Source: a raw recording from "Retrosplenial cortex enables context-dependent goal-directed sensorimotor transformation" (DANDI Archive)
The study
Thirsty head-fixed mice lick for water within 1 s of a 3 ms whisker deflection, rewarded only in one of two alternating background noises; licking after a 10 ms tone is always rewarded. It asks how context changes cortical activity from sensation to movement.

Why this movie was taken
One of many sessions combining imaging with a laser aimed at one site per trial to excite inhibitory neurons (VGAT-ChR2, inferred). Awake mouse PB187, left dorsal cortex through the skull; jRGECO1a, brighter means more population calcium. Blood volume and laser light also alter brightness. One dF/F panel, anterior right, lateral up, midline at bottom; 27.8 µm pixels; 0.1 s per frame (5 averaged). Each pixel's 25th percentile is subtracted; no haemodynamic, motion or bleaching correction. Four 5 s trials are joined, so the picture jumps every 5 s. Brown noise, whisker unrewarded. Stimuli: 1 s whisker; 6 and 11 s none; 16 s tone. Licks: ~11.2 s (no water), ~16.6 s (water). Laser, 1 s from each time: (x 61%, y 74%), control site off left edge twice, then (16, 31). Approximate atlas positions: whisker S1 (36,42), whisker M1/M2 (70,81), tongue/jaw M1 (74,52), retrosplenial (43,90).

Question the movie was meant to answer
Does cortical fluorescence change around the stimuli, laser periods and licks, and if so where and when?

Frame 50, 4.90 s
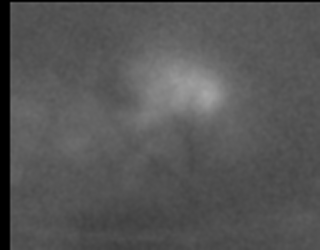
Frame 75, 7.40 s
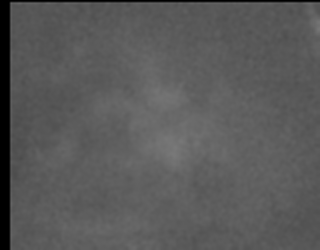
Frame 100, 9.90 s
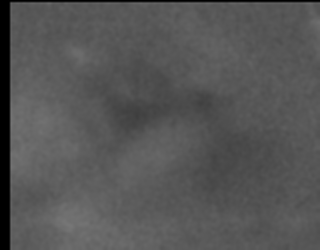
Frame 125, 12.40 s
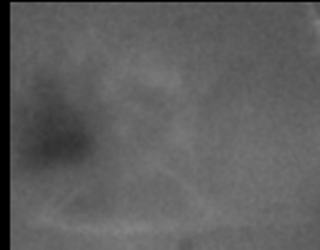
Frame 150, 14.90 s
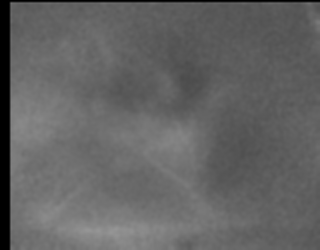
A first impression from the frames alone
The supposed control laser is followed by visual-cortex dimming that is neither steady nor confined to the light. Seen: visual cortex drops within 0.1-0.2 s of light onset in both control trials. It partly lifts under constant light at 6.2, 6.5 and 11.6 s, and in the second trial remains low at 12.4-12.5 s, after light-off at 12.0 s. Inference: scattered light may recruit inhibition while local activity escapes intermittently, or the mouse sees the light and visual cortex responds with prolonged suppression. The late tail suggests an added down state or blood-volume effect. It matters because this site serves as the control.

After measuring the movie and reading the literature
Off-brain control laser may quiet visual cortex
In all three control trials without a stimulus, all from one mouse, visual cortex darkened within 0.2 s of a blue laser aimed just outside the brain, but four control trials with a whisker touch and licking, in two other mice, showed no such sharp drop.

What cannot be tested here comes first: no opsin-negative calcium mouse with the control beam, no eye shielding and no spike recordings were available. The cause is therefore open, and the effect is counted in one mouse.

In this task half of the laser trials direct a blue beam just outside the brain as the reference. The first reader saw visual cortex darken in them. The pixels agree: both control-site trials fall, by 5.2% and 3.2% on average. The fall is abrupt, 4.5% in two frames, and a third such trial in another session of the same mouse falls 4.05%. None of 512 laser-free windows falls as far, though these overlap and some are truncated by the display range. So 3 of 3 no-stimulus control trials show it, all in PB187. Four control trials with whisker touch and licking, in PB188 and PB185, show no sharp drop. Their apparent relative dimming matches laser-free licking in PB187, so I do not count it.

The dimming is not steady. Brief lifts span visual cortex and a posterior-medial strip. Their spacing suggests about 3 Hz, but laser-free windows reach that amplitude. The late dimming after light-off occurs in one trial, at the limit of spontaneous dips; the other recovers within about 0.3 s. A separate down state is not needed.

Stray light recruiting inhibition in the nearest cortex is my leading inference, at about 0.45. No brightening precedes the fall, and inhibition in these mice spreads about a millimetre beyond the activated interneurons. Light through the eye has been found to raise visual firing instead. A tdTomato mouse shows no local dimming, with uncertain laser timing.

Several measurements go against it. On-brain beams 2.2-2.6 mm away lower visual cortex equally. The minimum is not at the edge. Signal was already falling before the laser in two of the three trials, and the 11 s trial includes a lick. One laser-free catch trial has a smaller local dip at its start, within spontaneous range. A seen beam, a trial cue or movement therefore remain possible.

The source uses beam-outside trials as its baseline. Passages I read do not report this dimming; Figure 4C's control images might show it. Nearest opened paper: PMC6892606, which already establishes spread beyond the light. What remains is a caution about one control beam. Averaging control-site catch trials per mouse, then adding opsin-negative calcium mice with shielded eyes, would decide it. Consequences for the paper's conclusions were not tested.

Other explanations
1. The mouse sees the beam and visual cortex is suppressed (about 0.25, inference). For: dimming fills visual cortex and is equal for on-brain beams 2.2-2.6 mm away; awake mouse V1 and retrosplenial cortex can oscillate together near 5 Hz. Against: 473 nm retinal stimulation raised mean firing in visual cortex; no brightening precedes the drop; rhythm not established.
2. Scanner sound, arousal, movement or a trial-start cue (about 0.15). For: a laser-free catch trial of PB187 has a local visual dip of -2.9 at its start; the 11 s trial includes a lick at about 11.2 s, so pre-lick movement may contribute. Against: that dip is at about the 1st percentile but within the movie's range (minimum -3.4), one trial; corner flicker unchanged, a crude movement test.
3. Spontaneous fall from a high state (about 0.1 for the onsets; about 0.6 for the late tail). For: V was high or already falling beforehand; dips of -2 to -3 occur without laser. Against: 5 of 5 no-stimulus laser onsets exceed the null.
4. Blood volume or direct light artefact (about 0.05). Against: rapid fall and 0.1 s lifts; no local dimming in tdTomato (raw V -0.4 in one window, with the whole field at -0.6). Slow blood volume could still add to the tail.

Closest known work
Nearest: PMC6892606 (opened, passages). Same: blue-light inhibition in VGAT-ChR2 cortex extends about 1 mm past activated interneurons. Differs: on-brain beams, spikes, rebound at offset. Left as new: only a dimming during an off-brain control beam, 3 trials of one mouse.
PMC11543908 (opened, passages): unintended visual-cortex response to 473 nm light without opsins. Differs: mean firing rises, fibre in brain, darkness; dim ambient light abolished it.
PMC4686123 (opened, passages): retinal activation by optogenetic light, strongest in red; no visual-cortex suppression.
PMC12894671 (opened, passages): 5 Hz V1 and retrosplenial oscillations. Differs: voltage imaging, gratings.
PMC12369306 (opened, passages): V1 after-effects of photoinhibition, some inhibition over 500 ms; anaesthetized.
PMC8018737, PMC12857275, PMC9376099, PMC5290324: abstracts only. No paper found in these searches images dimming under an off-brain control beam.

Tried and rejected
- Chance timing of onset drops: exceeds 512 laser-free windows, with the overlap and clipping limits above.
- Generality: not shown; 0 of 4 stimulated control trials in PB188 and PB185 drop sharply, and lick-free comparison was unavailable.
- 3.3 Hz rhythm: not accepted; 10 frames per second cannot exclude aliasing.
- Movement: corner flicker unchanged at 6 and 11 s; crude.
- Gradient from the edge as a light test: undecided because of possible edge attenuation.
- Ring test with on-brain beams: hidden near the beam by the photo-artefact; went partly against simple decay with distance.
- Tail as a separate down state: one trial, at the spontaneous limit.
- Processing: subtracting each pixel's 25th percentile only shifts the level; averaging five frames blurs onset to about 0.1 s; joins fall at 5, 10 and 15 s, not at laser onset. None should create the drop. The four-trial excerpt limits the count.

